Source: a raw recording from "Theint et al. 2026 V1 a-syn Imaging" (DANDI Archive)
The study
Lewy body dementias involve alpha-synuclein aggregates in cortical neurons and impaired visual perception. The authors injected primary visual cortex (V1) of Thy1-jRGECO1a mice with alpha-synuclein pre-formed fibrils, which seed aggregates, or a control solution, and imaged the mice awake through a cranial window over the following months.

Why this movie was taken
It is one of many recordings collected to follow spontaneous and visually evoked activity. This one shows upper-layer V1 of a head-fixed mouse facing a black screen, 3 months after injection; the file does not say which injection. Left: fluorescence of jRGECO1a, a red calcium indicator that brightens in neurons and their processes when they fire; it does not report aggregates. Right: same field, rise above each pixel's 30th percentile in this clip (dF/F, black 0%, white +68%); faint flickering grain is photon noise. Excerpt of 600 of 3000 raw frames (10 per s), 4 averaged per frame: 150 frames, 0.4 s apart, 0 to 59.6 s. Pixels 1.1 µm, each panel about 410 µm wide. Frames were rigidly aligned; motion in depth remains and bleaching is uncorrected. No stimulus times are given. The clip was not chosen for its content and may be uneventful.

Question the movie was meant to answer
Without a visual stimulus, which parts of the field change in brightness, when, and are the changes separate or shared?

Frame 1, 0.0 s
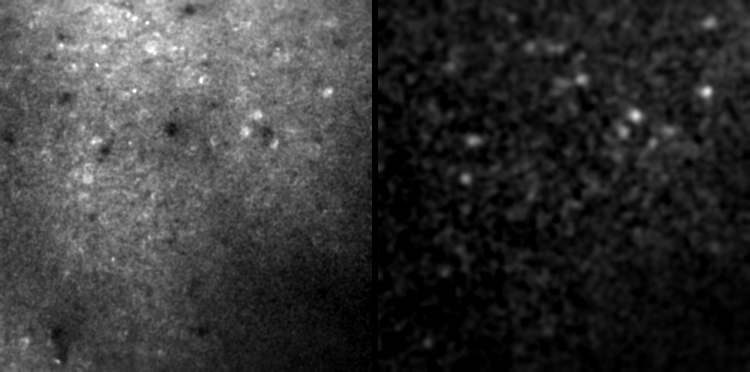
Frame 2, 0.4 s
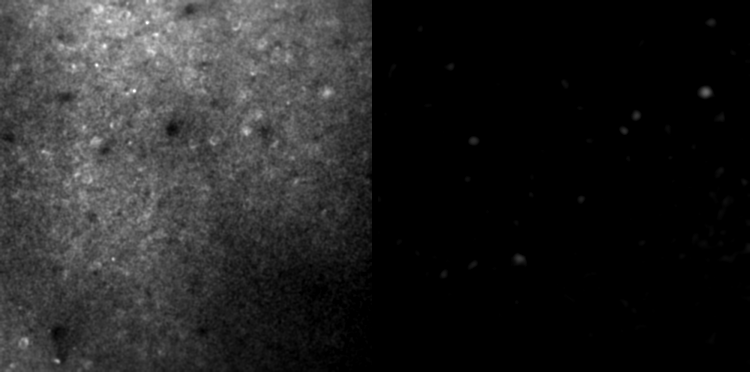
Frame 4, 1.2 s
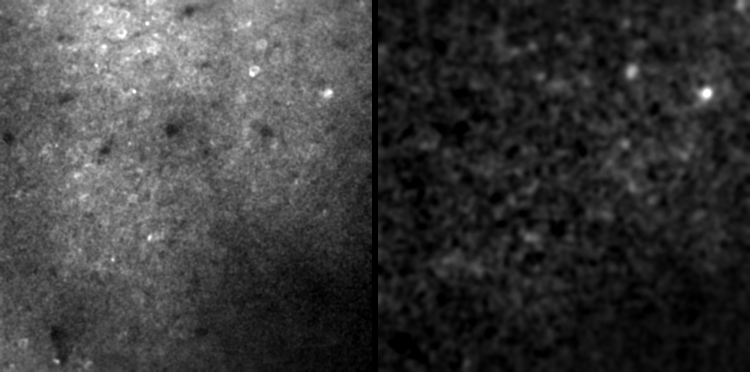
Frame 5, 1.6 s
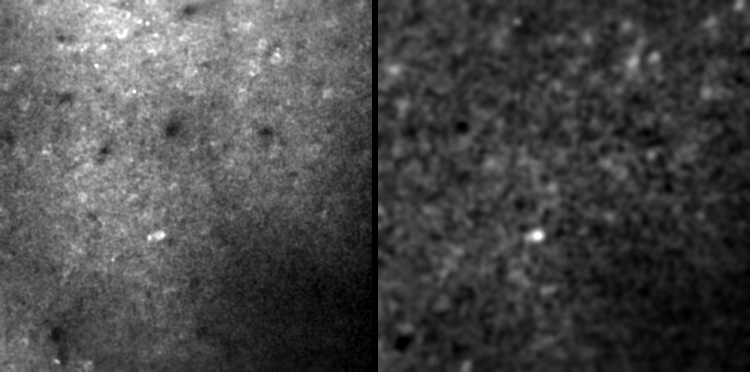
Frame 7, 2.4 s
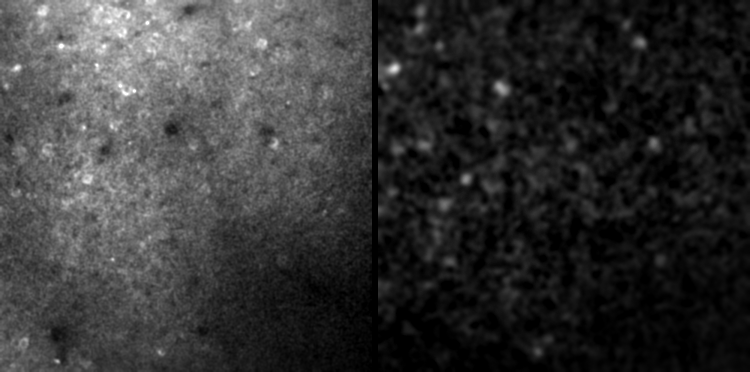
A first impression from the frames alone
Two far-apart objects go dark together as neuropil rises, an internal depth marker. Seen: at 1.6 s, while neuropil is at one of its highest levels, the dF/F panel has small round holes. Two fall on the sites of the compact left-half spot and the corner cell, which are bright together in frames such as 42.4 and 44.0 s. The notes follow these sites only when they brighten. Known: calcium entry in surrounding tissue should not make two remote objects lose light. Inference: tissue moved to a plane holding less of both, so part of the 1.6 s neuropil rise is optical. The reverse state (both bright, neuropil low) occurs near 38.8 s. Dips below baseline could therefore calibrate depth better than rises do.

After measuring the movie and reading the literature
Two cells fell quiet together, probably not depth
Two distant spots in mouse visual cortex look like dark holes at 1.6 s probably because both were quiet while the tissue around them brightened, although one is darker than this explains and a small shift in depth was not ruled out.

What cannot be settled comes first. There is no z-stack or second channel, so depth is not measured, and one prediction of my explanation failed for one of the two objects.

At 1.6 s the dF/F panel shows two round holes, on a compact spot and on a ring-shaped cell about 245 µm away. They are the two deepest deficits in the frame, at the brightest neuropil of the clip. Yet neither loses light: from 0.8 to 1.6 s they brighten 17.5% and 12.2% while their surrounds brighten 28% and 26%. Both of the two holes fall on sites whose 30th-percentile baseline is unusually far above their own low state, and the panel clips at zero. The display therefore helps make the holes: four-frame averaging, a baseline taken from this 60 s excerpt, and clipping would turn ordinary silence plus a diffuse rise into black. For the ring cell this predicts -0.023 and -0.030 is seen. For the spot it predicts +0.053 and -0.020 is seen, and none of 300 quiet positions fell so far under its own floor. Something further acts on the spot.

The objects are linked (r = 0.69), and the link extends to 13-14 loci above r 0.45, against 1-3 below -0.45. Weaker loci are more balanced, 31 positive to 22-26 negative, so a small two-signed component, such as depth motion, may be present. Quiet tissue also weakly follows the pair (0.12, null maximum 0.07).

A shift large enough to halve both objects should have dimmed other fine structure. Of 36 static bright spots, one lost contrast beyond 2 SD in frames 4-6 and three gained, while the two objects fell to 0.42 and 0.57 of their median contrast. These spots were chosen for steadiness, so the test is biased against depth. Since the line's half-decay is 110-180 ms, the slow shared fluctuations (0.8 s autocorrelation 0.48) suggest sustained activity; that is inference.

The event is single: 1 of 5 neuropil peaks here, and only 6 of 18 listed loci were low. Shared signal and neuropil are uncorrelated (-0.02), though the high-passed ring cell has r = -0.23. Across six movies, 31 of 60 deepest holes at neuropil peaks fell on the 5% of sites with the most elevated baselines, with one movie giving 1 of 10; frames away from peaks were not compared.

The depth-marker reading is not supported, though a small depth contribution stands open. Z-motion artefacts (PMC7318612) and V1 ensembles are known, and the source paper could not be read. What remains is an ordinary baseline effect on co-active structures.

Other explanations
1. Depth shift removes both objects and causes part of the neuropil rise (the reader's reading): about 15% as main cause; a small contribution is more likely than that. For: the spot's unexplained shortfall, the two-signed weak loci, the weak quiet-tissue trace, quiet-tissue contrast 3% low in frame 5 (about 1.2 SD); z-motion gives such signals. Against: 35 of 36 static bright spots did not fall beyond -2 SD; frame similarity 0.797 is about 1 SD below mean; other members are not at their minimum in frame 5 ((259,155) rank 27 and (46,61) rank 53 of 150).
2. Active suppression as neuropil rises: about 8%. For: frames 4-5, the spot's extra dip, and the ring cell's weak negative correlation (-0.23). Against: shared signal r = -0.02; joint lows also occur at the 2nd and 10th percentile of neuropil.
3. Lateral motion: about 3%. Residual shifts about 0.2 px SD; r with the group 0.12 and -0.23.
4. Noise: unlikely; the deficits span several frames and are the two deepest.
5. Filtering makes the correlation: unlikely; raw traces give r = 0.68.

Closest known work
Nearest opened: PMC7318612 (passages read): z-motion in awake mouse V1 brightens or dims regions, shifts commonly up to 5 µm, corrected with a vessel-channel reference volume. Same: concern about changes shared by distant objects. Differs: it measured depth; this movie has no reference, and 35 of 36 static spots keep their contrast.
PMC11015011 (passages read): V1 offsembles, neurons inactivated while others are active, more so when running. Same: a subset quiet as others rise. Differs: visual stimuli and repeats; here one event.
PMC8376248 (abstract only): co-active ensembles in spontaneous activity of awake V1. Same: scattered co-active group. Differs: identified cells tracked for weeks.
PMC6181368 (passages read): Thy1-jRGECO1a mice, half-decay 110-180 ms under anaesthesia; lysosomal background fluorescence. Bears on slow signals and steady puncta.
PMC5030095 (passages read): locomotion responses by cell type in darkness; no behaviour was recorded here.
Left as new: only this instance, a percentile baseline showing joint silence of two co-active sites as holes; no new principle.

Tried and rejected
Absolute loss of light in frame 5: rejected. General antiphase of the shared signal with neuropil to 2.4 s: rejected. My own claim that the shared signal is nearly all positive: narrowed. With the first filter 27 negative peaks passed -0.36 and 7 lay over 30 px from a listed site; with wide backgrounds 22-26 negatives remain. My claim that floor plus diffuse rise explains both holes: holds for the ring cell, fails for the spot. A quiet-tissue value of 0.25 was partly filter rings and fell to 0.12 after wider masking; an injected lateral shift gave 0.39, so that test sees lateral motion but is not calibrated for depth. Static-spot test: all 36 were selected for low variance over the clip, which biases against spots that depth motion would modulate. Group loci were picked by correlation with the pair. Gaussian fits for the ring cell and (46,61) in dim states were unreliable.

